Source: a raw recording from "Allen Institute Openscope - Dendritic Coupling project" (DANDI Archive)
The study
Two-photon calcium imaging at two depths of visual cortex in awake head-fixed mice, free to run on a wheel, asks whether coupling between apical dendrites and cell bodies depends on how well visual input matches predictions. Mice were habituated to Gabor sequences and natural movies whose patterns were violated in later sessions.

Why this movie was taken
It is one excerpt of many, not chosen for its content, with movies in their habitual forward direction. Female mouse 621602 (Rbp4-Cre;Camk2a-tTA;Ai93, 164 days), lateromedial visual area; GCaMP6f in layer 5 pyramidal neurons brightens as calcium rises with activity. Left: nominal depth 11 µm, aimed at apical dendrites; right: 343 µm, aimed at cell bodies. The planes were recorded simultaneously at 11.2 Hz; a bright cell can ghost at the same spot in the other panel. The clip runs 0 to 42.55 s, 160 frames, each averaging 3 raw frames (about 0.27 s), denoised, fixed contrast set separately per panel. 'Touch of Evil' 0.8–9.8 and 10.8–19.8 s; 'worms' 20.8–29.8, 30.8–39.8 and from 40.8 s; 1 s blanks between. Running speed 0 throughout. Scale not recorded.

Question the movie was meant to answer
When and where does fluorescence change in each plane, and do changes relate to the movies, the blanks or the other plane?

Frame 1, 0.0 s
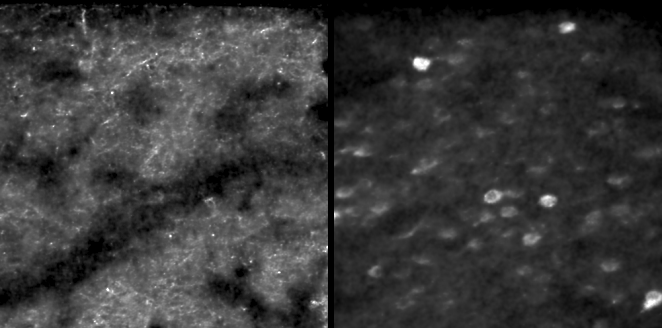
Layer 5 pyramidal neurons are being watched at both ends: their cell bodies lie deep, while their apical dendrites climb to branch as tufts near the brain surface. From other work, sensory input arrives mostly on basal and proximal dendrites and feedback from higher areas on the tuft. Back-propagating spikes and dendritic calcium spikes can link the two compartments, and the experiment asks whether that link changes when visual input breaks a learned prediction. Here the mouse sits still and sees the movies in their habitual direction, so this clip shows the expected condition.

Now, just before the first movie, the superficial plane holds a dense felt of fine processes and bright puncta, probably tuft branches, with spines or branches crossing the plane. Blood vessels, which lack GCaMP6f, probably make the broad dark band and patches. In the deep plane several somata show a bright cytoplasmic ring around a dark nucleus, as expected for an indicator largely kept out of the nucleus. A few are much brighter and look filled, from either high calcium or heavy expression; one frame cannot separate these. Many others are dim, suggesting low activity, weak expression or an out-of-focus position. No dendrite can yet be assigned to a soma.

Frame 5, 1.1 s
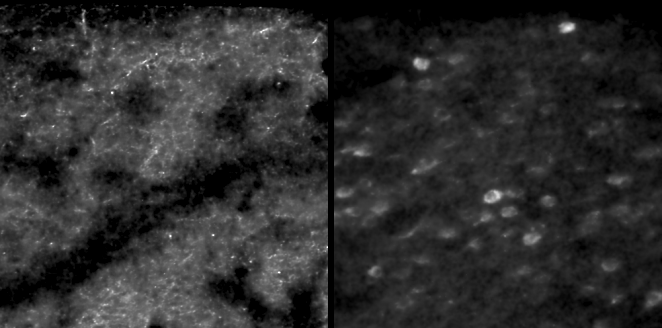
One layer 5 neuron at the centre of the deep plane probably fires a short burst before the movie begins. Its ring-shaped soma saturates at 0.3 to 0.5 s, then is falling by 0.8 s and nearly back to its starting level by 1.1 s. Spikes open voltage-gated calcium channels quickly, while the slower decay reflects calcium clearance and GCaMP6f unbinding. Because this starts during the blank, it looks spontaneous rather than movie-evoked.

Three other somata fade steadily from the first frame: its neighbour and the soma at the lower edge lose most of their signal by 1.1 s, and the filled upper-left soma loses about half. Their brightness was therefore mostly high calcium from activity before the clip. The filled soma near the upper border does not change, so heavy indicator expression is likelier there.

No soma clearly brightens in the movie's first 0.3 s. A few short superficial branches that were lit in the first frame also fade by 0.8 s, probably the end of a tuft event that began before the clip. The ring in the superficial plane is a ghost of the central soma, not tuft activity. The superficial felt dims, but the vessel shadows and the deep plane dim with it, so background light is the likelier cause.

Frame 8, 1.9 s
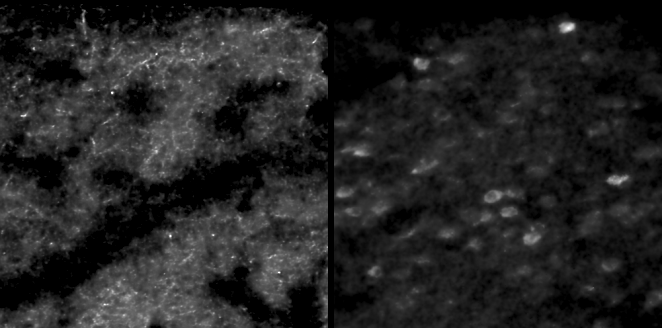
A layer 5 neuron toward the right side of the deep plane probably starts firing soon after the movie begins. Its soma is modest at 1.1 s, brightens sharply by 1.3 s and stays high through 1.9 s, longer than a single frame's flicker. That plateau suggests repeated spikes refilling calcium, although GCaMP6f's slow decay prolongs any burst. An onset roughly 0.3 to 0.5 s into the movie fits a response to its early content, but one presentation cannot exclude spontaneous firing; the repeat at about 11.1 to 11.3 s is the test.

The central soma keeps fading, and a small neighbour to its right and the lower-edge soma also dim, as calcium clears without visible renewed firing. Responses are therefore sparse rather than a population-wide onset burst.

The superficial felt darkens gradually, but its resolved branches stay visible. The deep plane darkens by the same amount and the vessels reach the floor of the display, so this is probably less background light, perhaps from a darker screen, rather than a drop in neuropil or tuft activity. No tuft event accompanies the active soma.

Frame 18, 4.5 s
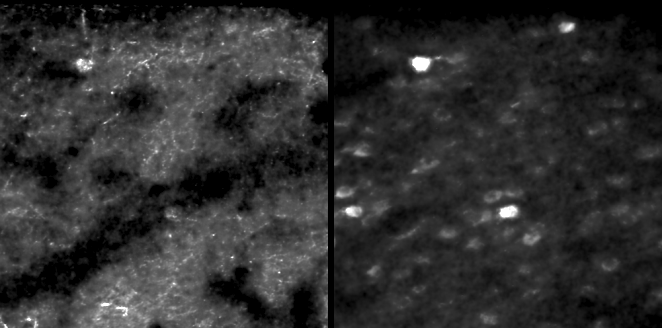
Several layer 5 neurons now probably fire strongly within about half a second, about 3.5 s into the movie. The upper-left soma leads: it brightens slightly by 4.0 s and saturates at 4.3 s, while a thin process beside it also lights up. A soma at the left edge and one just below the central cell, both quiet until 4.0 s, start rising at 4.3 s and peak together at 4.5 s. Most others stay dim. Shared drive from the movie could synchronise them, but so could a spontaneous network event; the repeat near 14.0 to 14.5 s can help decide. The earlier right-side cell falls back by 2.7 s, so its firing was brief.

In the superficial plane, short branches near the lower-left edge start to brighten at 4.3 s and peak at 4.5 s with no matching soma below, so this is probably the first tuft calcium event to begin within the clip. Its coincidence suggests back-propagating or dendritic spikes, though its parent neuron is unknown. The upper-left superficial blob is a ghost.

A short deep process peaks earlier, at 3.7 to 4.0 s, suggesting a dendrite of an unidentified cell.

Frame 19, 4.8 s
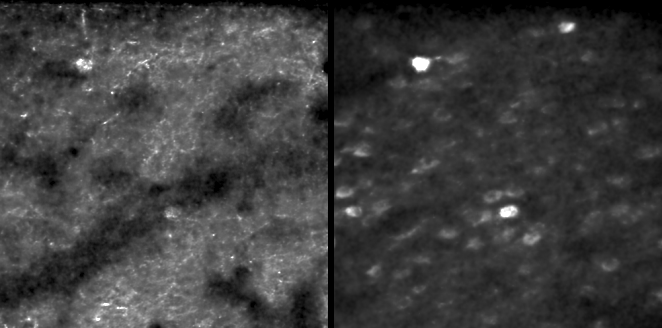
The burst is ending in some layer 5 neurons and may be continuing in others. The left-edge soma has lost much of its brightness within one frame, and its paler nucleus-sized centre shows again, so it probably fired only briefly and is now clearing calcium. The soma just below the central cell dims less, while the upper-left soma stays saturated, which hides whether it is still firing or has begun to decline.

The lower-left tuft branches fade over the same interval. That fits a short calcium event rather than a long dendritic plateau; thin dendrites clear calcium quickly because of their high surface-to-volume ratio. Their parent neuron remains unknown.

The superficial felt brightens broadly, but this is probably background light rather than tuft-wide firing. The vessel shadows, which hold no GCaMP6f, fill in too, and the deep plane rises at the same moment down to its darkest tissue, while fixed puncta stay in place. Light leaking from a brighter movie scene would do this to both planes at once.

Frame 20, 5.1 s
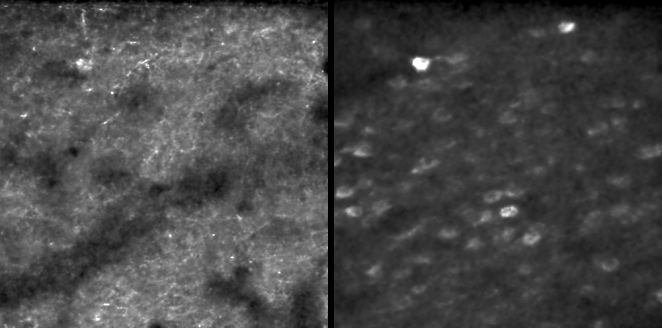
The layer 5 neurons that fired together are now mostly clearing calcium, with no sign of a second burst among them. The soma just below the central cell drops from near saturation to a patterned ring with a visible darker nucleus. The left-edge soma dims further but more slowly, as expected in the tail of a decay.

The upper-left soma, whose state was hidden by saturation, also appears past its peak. A less bright notch opens at its edge, and its unsaturated ghost in the superficial plane weakens. It remains the brightest cell, so it probably fired the most spikes or carries more indicator. The thin process beside it fades more clearly than the soma, consistent with faster clearance in a thin neurite.

Two cells at the right edge brighten modestly, perhaps beginning weaker, later responses; one frame is not enough to tell. The lower-left tuft branches keep fading and no new branch lights up, while the superficial felt stays diffusely raised.

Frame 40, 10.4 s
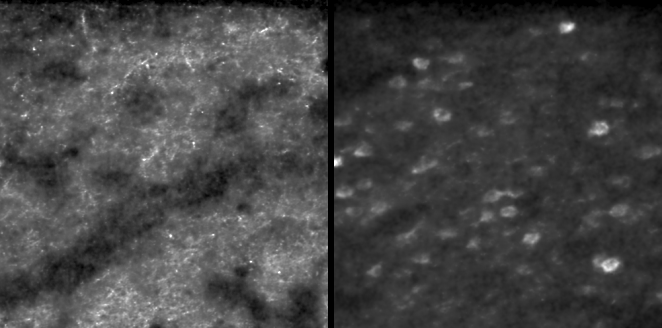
The layer 5 neurons fire in changing small groups late in the movie, rather than holding one shared state. The upper-left soma, dimming at 5.9 s, recovers by 7.0 s, saturates again at 7.5 to 8.0 s and then fades, so it probably fires a second burst; a soma cut off by the left border peaks with it at 7.5 s. By 9.6 s that border soma fires again, with a soma below the upper-left cell, one on the right side and one at the lower right. At 10.4 s, in the blank, the lower-right cell's neighbour peaks, perhaps an offset response or spontaneous firing.

Scattered tuft branches in the upper superficial plane brighten at 5.6 to 5.9 s and fade by 6.7 s without any clear somatic rise. In primary visual cortex almost every tuft event also appears in its own soma (PMC6974354), so parents outside the deep plane are likelier than purely local calcium events.

A second tuft event accompanies the late somatic group. Short branches in the upper centre, beside the vessel and near the right edge light at 9.6 to 10.2 s and fade by 10.7 s. None of them took part at 5.9 s, so different branches are active, and their timing fits back-propagating spikes or shared input.

The right-edge brightening noted at 5.1 s did not last. Repeats near 15.9, 17.8 and 19.6 s would test movie locking.

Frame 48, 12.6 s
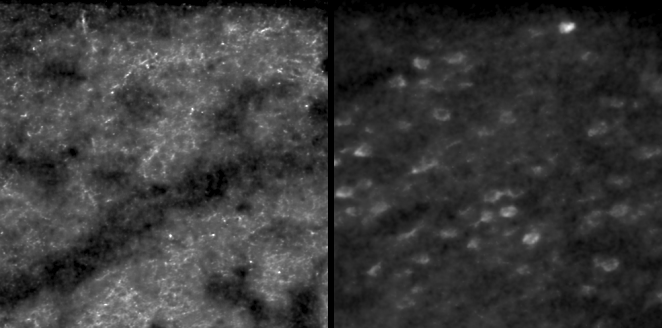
A small set of layer 5 neurons fires as the first movie restarts, but not the set that fired after its first onset. The soma just below the central cell, one of the three that fired at 4.5 s, is dim in the blank at 10.7 s, rises by 11.2 s, saturates at 11.5 s and is mostly cleared by 12.3 s, as expected for one short burst. A left-edge soma brightens more weakly alongside it.

The right-side response seen at 1.3 to 1.9 s has no counterpart: no right-side soma rises after this onset. That weakens the reading of it as a reliable early-movie response. The lower-right soma that peaked in the blank simply decays.

Lower-left tuft branches and short processes near the right edge light up at 11.2 to 11.5 s and are largely gone by 11.8 s. The lower-left branches lie where the 4.5 s event occurred, now at a different movie time but again with the soma just below the central cell, while the other two members of the 4.5 s group stay quiet. That makes this cell the best candidate parent so far, through back-propagating spikes, although shared input could also link them.

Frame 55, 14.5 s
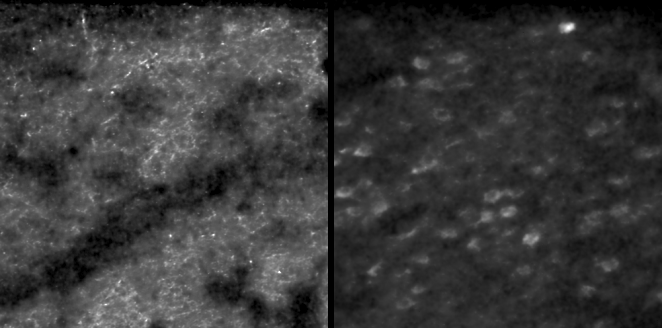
The layer 5 neurons fail the repeat test: the group that fired together at 4.5 s stays quiet at 14.5 s, the matching moment of the same movie. The upper-left soma remains a modest ring, and neither the left-edge soma nor the one just below the central cell jumps. The lower-left tuft branches also show no new event. That weakens a fixed, movie-locked drive and favours a spontaneous network event, although cortical responses vary between trials and two presentations cannot exclude an unreliable or slightly later response.

Several somata, including the left-side soma and the lower-right one that peaked in the blank, fade slowly, probably as calcium returns toward baseline without renewed firing. The filled upper cell stays bright throughout, which fits heavy indicator expression or persistently high calcium better than discrete bursts.

The superficial branch mesh looks slightly crisper beside the vessel, but the vessel shadow changes too, so a small focus shift is as likely as tuft activity.

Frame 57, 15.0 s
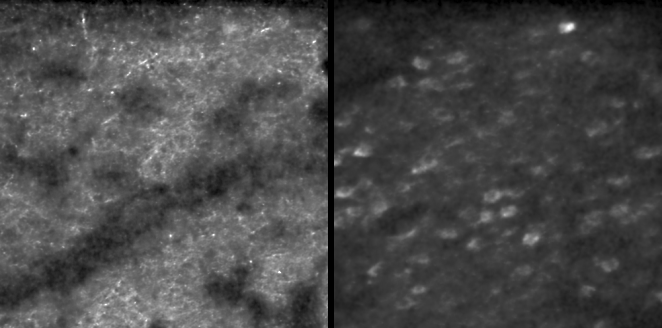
The layer 5 neurons stay in their low-activity state. No soma jumps and no new tuft branch lights up, so the group burst seen at 4.5 s has not simply arrived half a second late on this repeat. The left-side soma and several others look slightly brighter, but the tissue between them rises too, so this is not evidence of new spikes.

The clear change is a diffuse rise across the superficial felt over about half a second, filling in the vessel shadows while fixed puncta hold their positions. The deep plane rises at the same moment, and the vessels and the darkest deep tissue gain about as much light as each other. A similar rise came at 4.8 s, the matching moment of the movie. That recurrence, now without a somatic burst, argues against activity spreading from the earlier burst, and its spread over cell-free vessels and both depths argues against neuropil. Light leaking from a brighter movie scene is the most likely cause, so it carries no sign of tuft firing.

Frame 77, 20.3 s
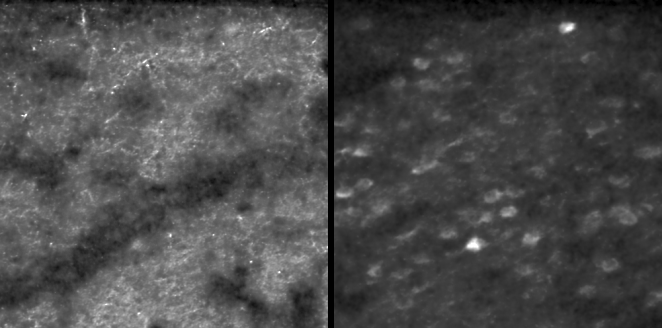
One layer 5 neuron partly passes the repeat test. The upper-left soma is an ordinary ring at 16.9 s, brightens strongly at 17.7 s and is largely back by 18.5 s, at the moment equivalent to its saturation near 7.8 s. The repeat is shorter and weaker, so it favours movie-driven firing only modestly. The tuft branches that lit at 5.9 s do not return near 15.9 s; only a few isolated puncta and short segments elsewhere brighten between 15.3 and 16.6 s.

Other somata fire one after another: a lower-right cell at 16.9 s, a left-edge cell at 17.9 s, then a right-side cell and one below the central cluster at 19.0 s. That last cell stays saturated to 20.1 s, probably from a strong or repeated burst, and is only starting to clear calcium at 20.3 s. The superficial blob at its peak is its ghost. The earlier late-movie group does not return together at 19.6 s.

The soma just below the central cell gives a third, smaller burst at 19.8 s, and this time the lower-left tuft branches stay dark. In primary visual cortex small somatic events often fail to reach the tuft (PMC6974354), so this does not exclude a connection. In this blank no lower-right soma peaks, which weakens the offset-response reading from 10.4 s.

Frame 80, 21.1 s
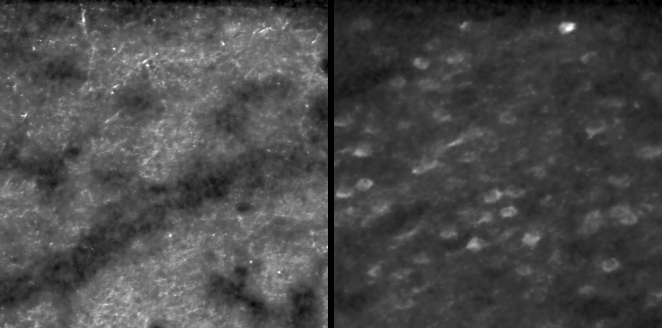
As a new movie, 'worms', begins at 20.8 s, the layer 5 neurons again show no population-wide onset burst. The cell below the central cluster returns from saturation to a modest patterned soma in under a second, a smooth decay that fits calcium clearance after one burst. The left-border soma also dims. Its neighbour just above brightens by 20.6 s, still in the blank, then holds and slips slightly by 21.1 s, so this probably weak firing was not triggered by the new movie.

A thin oblique process in the deep plane brightens progressively through 21.1 s without an identifiable soma joining it. It is probably a dendrite of a cell outside the plane, and its rise straddles movie onset. A small structure near the upper border lights up only at 21.1 s. That could be an early response to 'worms', which the repeats near 31.1 and 41.1 s can test.

No superficial tuft branch clearly joins in; several puncta fade.

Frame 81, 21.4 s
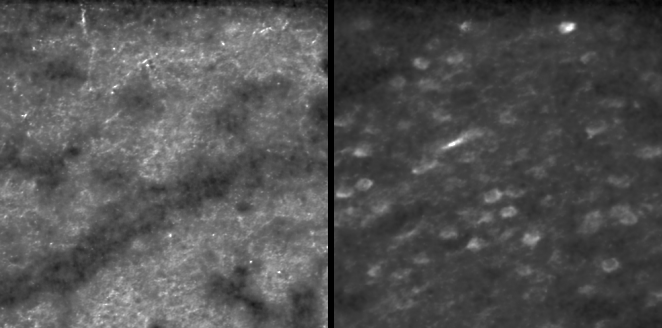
A dendrite in the deep plane undergoes a strong calcium rise about half a second into 'worms'. The thin oblique process, already climbing at 21.1 s, now brightens sharply along its central stretch, while the neighbouring segment to its lower left does not follow and may belong to another cell. Many faint processes here share this slant, so it is probably an apical trunk crossing the plane from a deeper soma. Back-propagating spikes could drive the rise, as could a local dendritic event; without its soma or tuft in view, these cannot be separated. The climb began around movie onset, so the steep phase could still be movie-driven; 31.4 s tests that.

The structure near the upper border stays lit and looks more soma-like, so this was more than a one-frame flicker. Other somata hold steady or fade.

The superficial felt lightens, but the vessel shadows and the darkest deep tissue gain about as much, and no tuft branch stands out. Screen light scattered into both planes is therefore likelier than neuropil activity.

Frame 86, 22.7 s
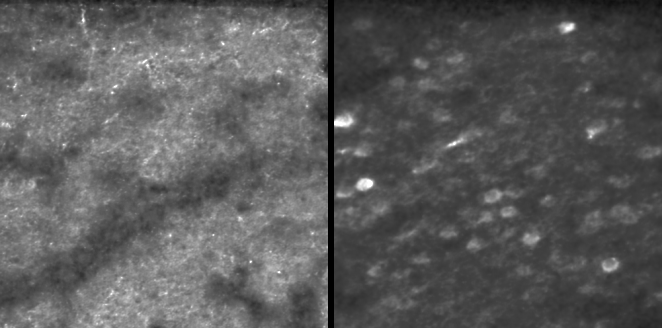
Two layer 5 neurons probably fire strong bursts together about 1.9 s into 'worms', after roughly a second of quiet. The left-side soma and one cut off by the left border, which was barely visible, both jump to near saturation within one frame at 22.7 s. The lower-right ring and a right-side cell brighten more modestly, while most others stay unchanged. Shared movie drive or another spontaneous network event could explain this; 32.7 s is the test.

The oblique dendrite peaks at 21.4 s, has largely faded by 21.9 s, then partly recovers from 22.5 s. This second, smaller calcium rise begins just before the somatic group, so those bursts cannot have started it. The structure near the upper border is almost gone by 21.7 s, so it now looks more like a thin neurite than a soma.

A few left-edge puncta in the superficial plane brighten with the somata. The one matching the border soma is probably its ghost; a small cluster above it has no somatic match and may be real tuft activity.

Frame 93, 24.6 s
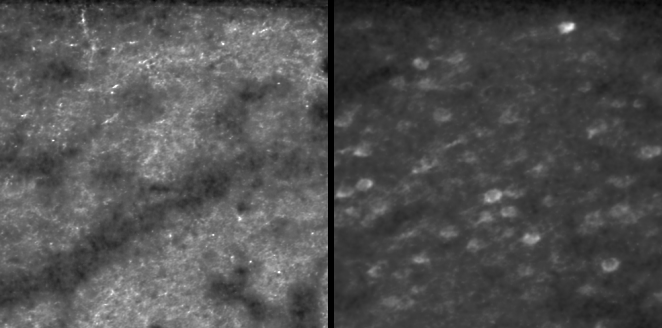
The two layer 5 neurons that burst together at 22.7 s now separate. The border soma is falling by 23.3 s and is a dim ring by 23.5 s, while the left-side soma stays near saturation to 23.3 s and returns to a modest ring only at 24.6 s. It probably fired more spikes, though saturation may hide an equally early start to its decline. The lower-right ring also fades, and the oblique dendrite dims steadily, so its second calcium rise was brief.

As they clear, activity passes to other cells. A soma in the central cluster brightens between 23.5 and 24.1 s and then decays slowly, while a right-edge soma rises more weakly. That is about 3.3 s into 'worms', so 34.1 s tests movie locking.

In the superficial plane, a short branch in the upper part flashes at 24.1 s, and fine right-edge processes stand out from 24.4 s. Neither lies over a newly active soma, so both are probably tuft events rather than ghosts, though deeper vessel shadows mean a focus change could sharpen the right-edge processes.

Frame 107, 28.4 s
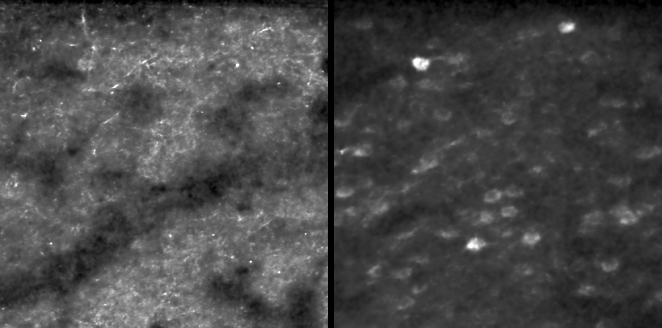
The tuft of one or more layer 5 neurons shows its clearest calcium event so far, about 5.7 to 6.2 s into 'worms'. Central superficial branches rise by 26.5 s, then scattered branches across the upper plane and at its right edge peak at 26.8 to 27.0 s and mostly fade by 27.8 s. Vessel shadows stay dark, so this is not shared background light.

Two groups of deep cells bracket it. At 26.2 s a lower-right soma and what looks like a small soma at the lower-left end of the oblique dendrite burst together, and a process further to the lower left lights at 26.5 s with the first central branches. The thin oblique stretch that rose at 21.4 s stays dark, so it probably belongs to a different cell from its neighbour. At 26.8 s an upper-right soma jumps and the upper-left soma starts to climb, saturating at 27.0 to 28.1 s. Back-propagating or dendritic spikes in any of these could drive the branches, though no connection is traced; the upper-left cell lags too much to have started the event. The round superficial patch is its ghost.

The upper-left cell fired at similar latency in the other movie, weakening its content-specific reading from 20.3 s. A soma below the central cluster jumps at 27.8 s, peaks at 28.1 s and is falling by 28.4 s. Repeats near 36.5 to 38 s test locking.

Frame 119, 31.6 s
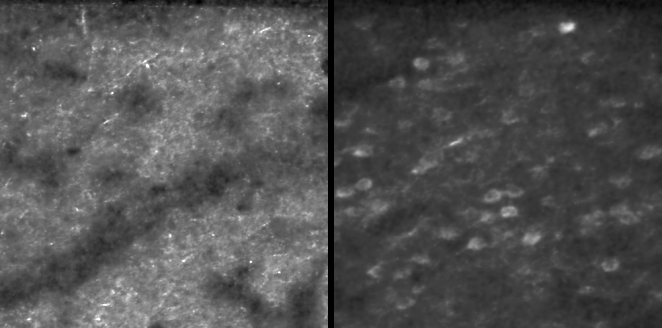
One layer 5 dendrite brightens again near its earlier moment, but the repeat test is weaker than it looks. The deep oblique process stays flat through the blank and to 31.0 s, then its central stretch brightens by 31.6 s, about 0.8 s into 'worms', close to its rise at 21.4 s but only about half as large. The lower-left neighbour again does not follow. The same stretch also flashed equally strongly at 28.6 s, late in the previous showing, so its calcium rises are not confined to movie onset, and chance is a serious alternative; 41.4 s is a third test. The structure near the upper border does not clearly relight.

Before this, a lower-left soma flashes at 28.9 s and is back by 29.4 s, a brief burst. The cell below the central cluster dips at 28.6 s, fires a second burst that saturates it at 28.9 to 29.4 s, then clears calcium over about two seconds; the superficial spot below the vessel is its ghost. A right-side soma peaks alongside it at 29.2 s, as these two cells also did at 19.0 s. A left-edge soma emerges as a ring from 30.0 s, in the blank, and strengthens slowly, suggesting sparse, repeated spikes unrelated to movie onset.

Upper-right superficial puncta light briefly at 30.2 to 30.5 s without a matching soma, so this is probably spontaneous tuft activity.

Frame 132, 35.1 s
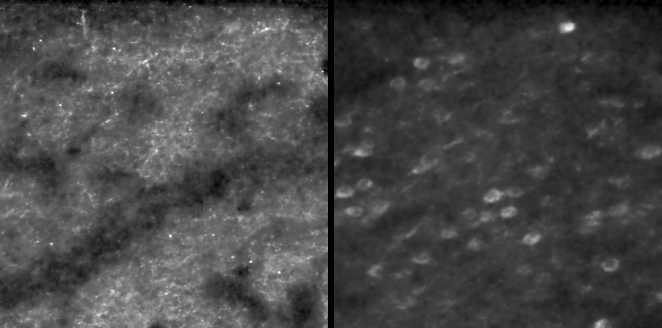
Some layer 5 neurons now pass the repeat test, supporting partial movie locking. The left-side soma jumps at 32.6 s, peaks at 32.9 s and is a ring again by 34.0 s, while a lower-right ring peaks more weakly at 32.9 s. Both match the 22.7 to 23.0 s group in cell and latency, but the border soma stays dim, so the ensemble is only partly reproduced. The central soma then brightens, peaking near 34.5 s but more weakly than at its earlier matching moment, while a right-edge soma stays only slightly raised from 32.9 s. Chance remains possible with two showings.

The oblique dendrite fades by 32.1 s without its earlier clear second rise.

The soma just below the central cell bursts at 31.8 s, and the short lower-left tuft branches brighten in the same frame, both fading by 32.4 s. These branches have lit three times, at 4.5, 11.5 and 31.8 s, each time with this same soma, whereas its other companions changed. That makes it a likely parent, or a cell sharing their input, though no connection is traced.

By 35.1 s a soma at the lower border lights up. The superficial felt, vessel shadows and deep plane darken together by similar amounts, as they did at the matching moment near 25 s, so dimmer screen light is likelier than tuft silence.

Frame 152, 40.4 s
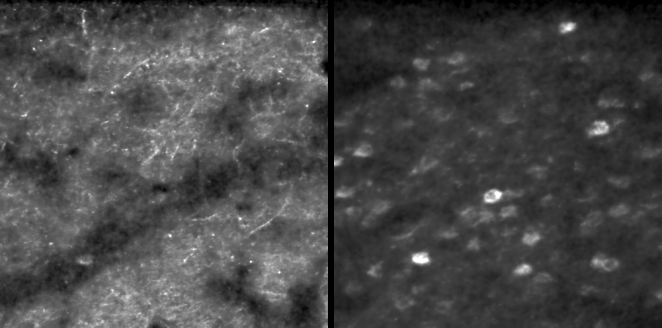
The layer 5 neurons do not repeat the 27 s event in order. The upper-left soma rises only modestly near 37 s, so its late bursting is not reliably locked to 'worms'. Instead, a left-edge soma fires at 36.4 s, and a lower-left soma and one in the lower right burst at 37.5 to 37.7 s with a soma in the central cluster.

From 38.3 s, upper central and right tuft branches light strongly, peaking at 38.5 s, about 1.5 s later in the movie than the earlier tuft peak, and have mostly faded by 39.3 s. A border soma and a right-side cell brighten alongside them, followed by a lower-right cell at 39.6 s. The same three cells fired together with a tuft event at 9.6 to 9.9 s in the other movie. They therefore look like a recurring group, but almost none of the branches are shared between the two events, so no fixed branch-to-soma link follows.

The central soma saturates at 39.6 s, just before the movie ends, then clears to a ring; its superficial patch is a ghost. The lower-left soma saturates again at 39.9 s as the screen goes blank, and by 40.4 s the neighbour of the 37.7 s lower-right cell brightens in turn, so adjacent cells act independently.

Fine superficial branches persist across 39.6 to 40.4 s, but vessel detail changes too, so a focus shift may reveal them.

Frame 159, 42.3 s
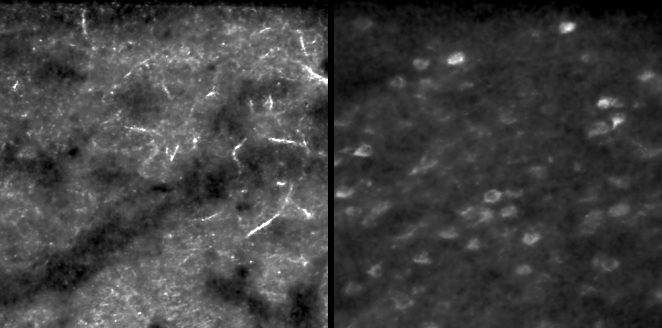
The layer 5 tufts produce the strongest calcium event of the clip, about 0.9 s into the third 'worms' showing, and it moves through different branches in turn. One upper branch and a spot near the vessel lead at 41.2 s and peak at 41.5 s, as a soma at the right edge rises and peaks at the same moment. By 41.7 s many segments across the central and right superficial plane are bright, several having been visible in place as faint processes before, and two adjacent right-side somata jump with them. At 42.3 s a horizontal branch toward the right and another near the upper right light newly, while the first has faded; a soma beside the upper-left cell jumps in that frame, and the upper-left cell itself stays quiet. This order suggests several parent neurons firing in succession, through back-propagating spikes or shared input, but no connection is traced, and ghosts may add light to branches overlying active somata. The vessel shadows stay dark, arguing against background light.

No comparable tuft event followed the two earlier 'worms' onsets, and the deep oblique dendrite shows no third rise, weakening movie locking for both. The test is imperfect, because the background light that rose within about a second of both earlier onsets falls this time. The lower-left and central somata simply clear calcium.

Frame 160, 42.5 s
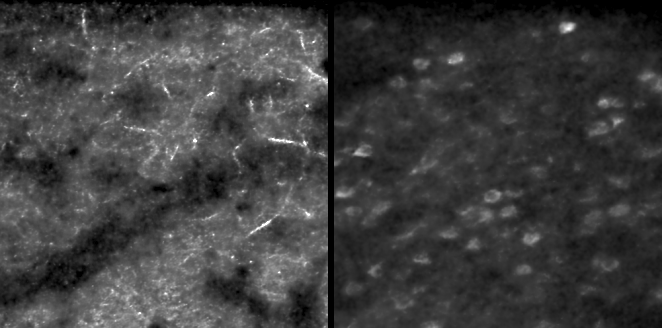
The strong tuft event is now ending unevenly, as most superficial branches of the layer 5 neurons clear calcium. Within one frame, the kinked branch above the vessel and several short upright processes dim sharply, a speed that fits brief calcium entry into thin dendrites. The horizontal branch toward the right stays bright, but it lit only one frame earlier, so it is probably just later in the sequence rather than sustained by different input. The long lower-right branch, bright since 41.7 s, dims least, which a thicker shaft, saturation or continuing input could explain. These differences again suggest several parent neurons or branch-specific activity. A punctum near the right edge newly lights, but with only one frame it may be flicker.

In the deep plane, the two adjacent right-side somata fade with the branches, and the soma beside the upper-left cell drops straight after its jump, so its burst was brief. A small right-edge soma brightens weakly beside the one that peaked at 41.5 s, the only clear new somatic rise, while others hold. The planes thus decline together, consistent with back-propagating spikes or shared input, but the clip ends without tracing any branch to a soma.

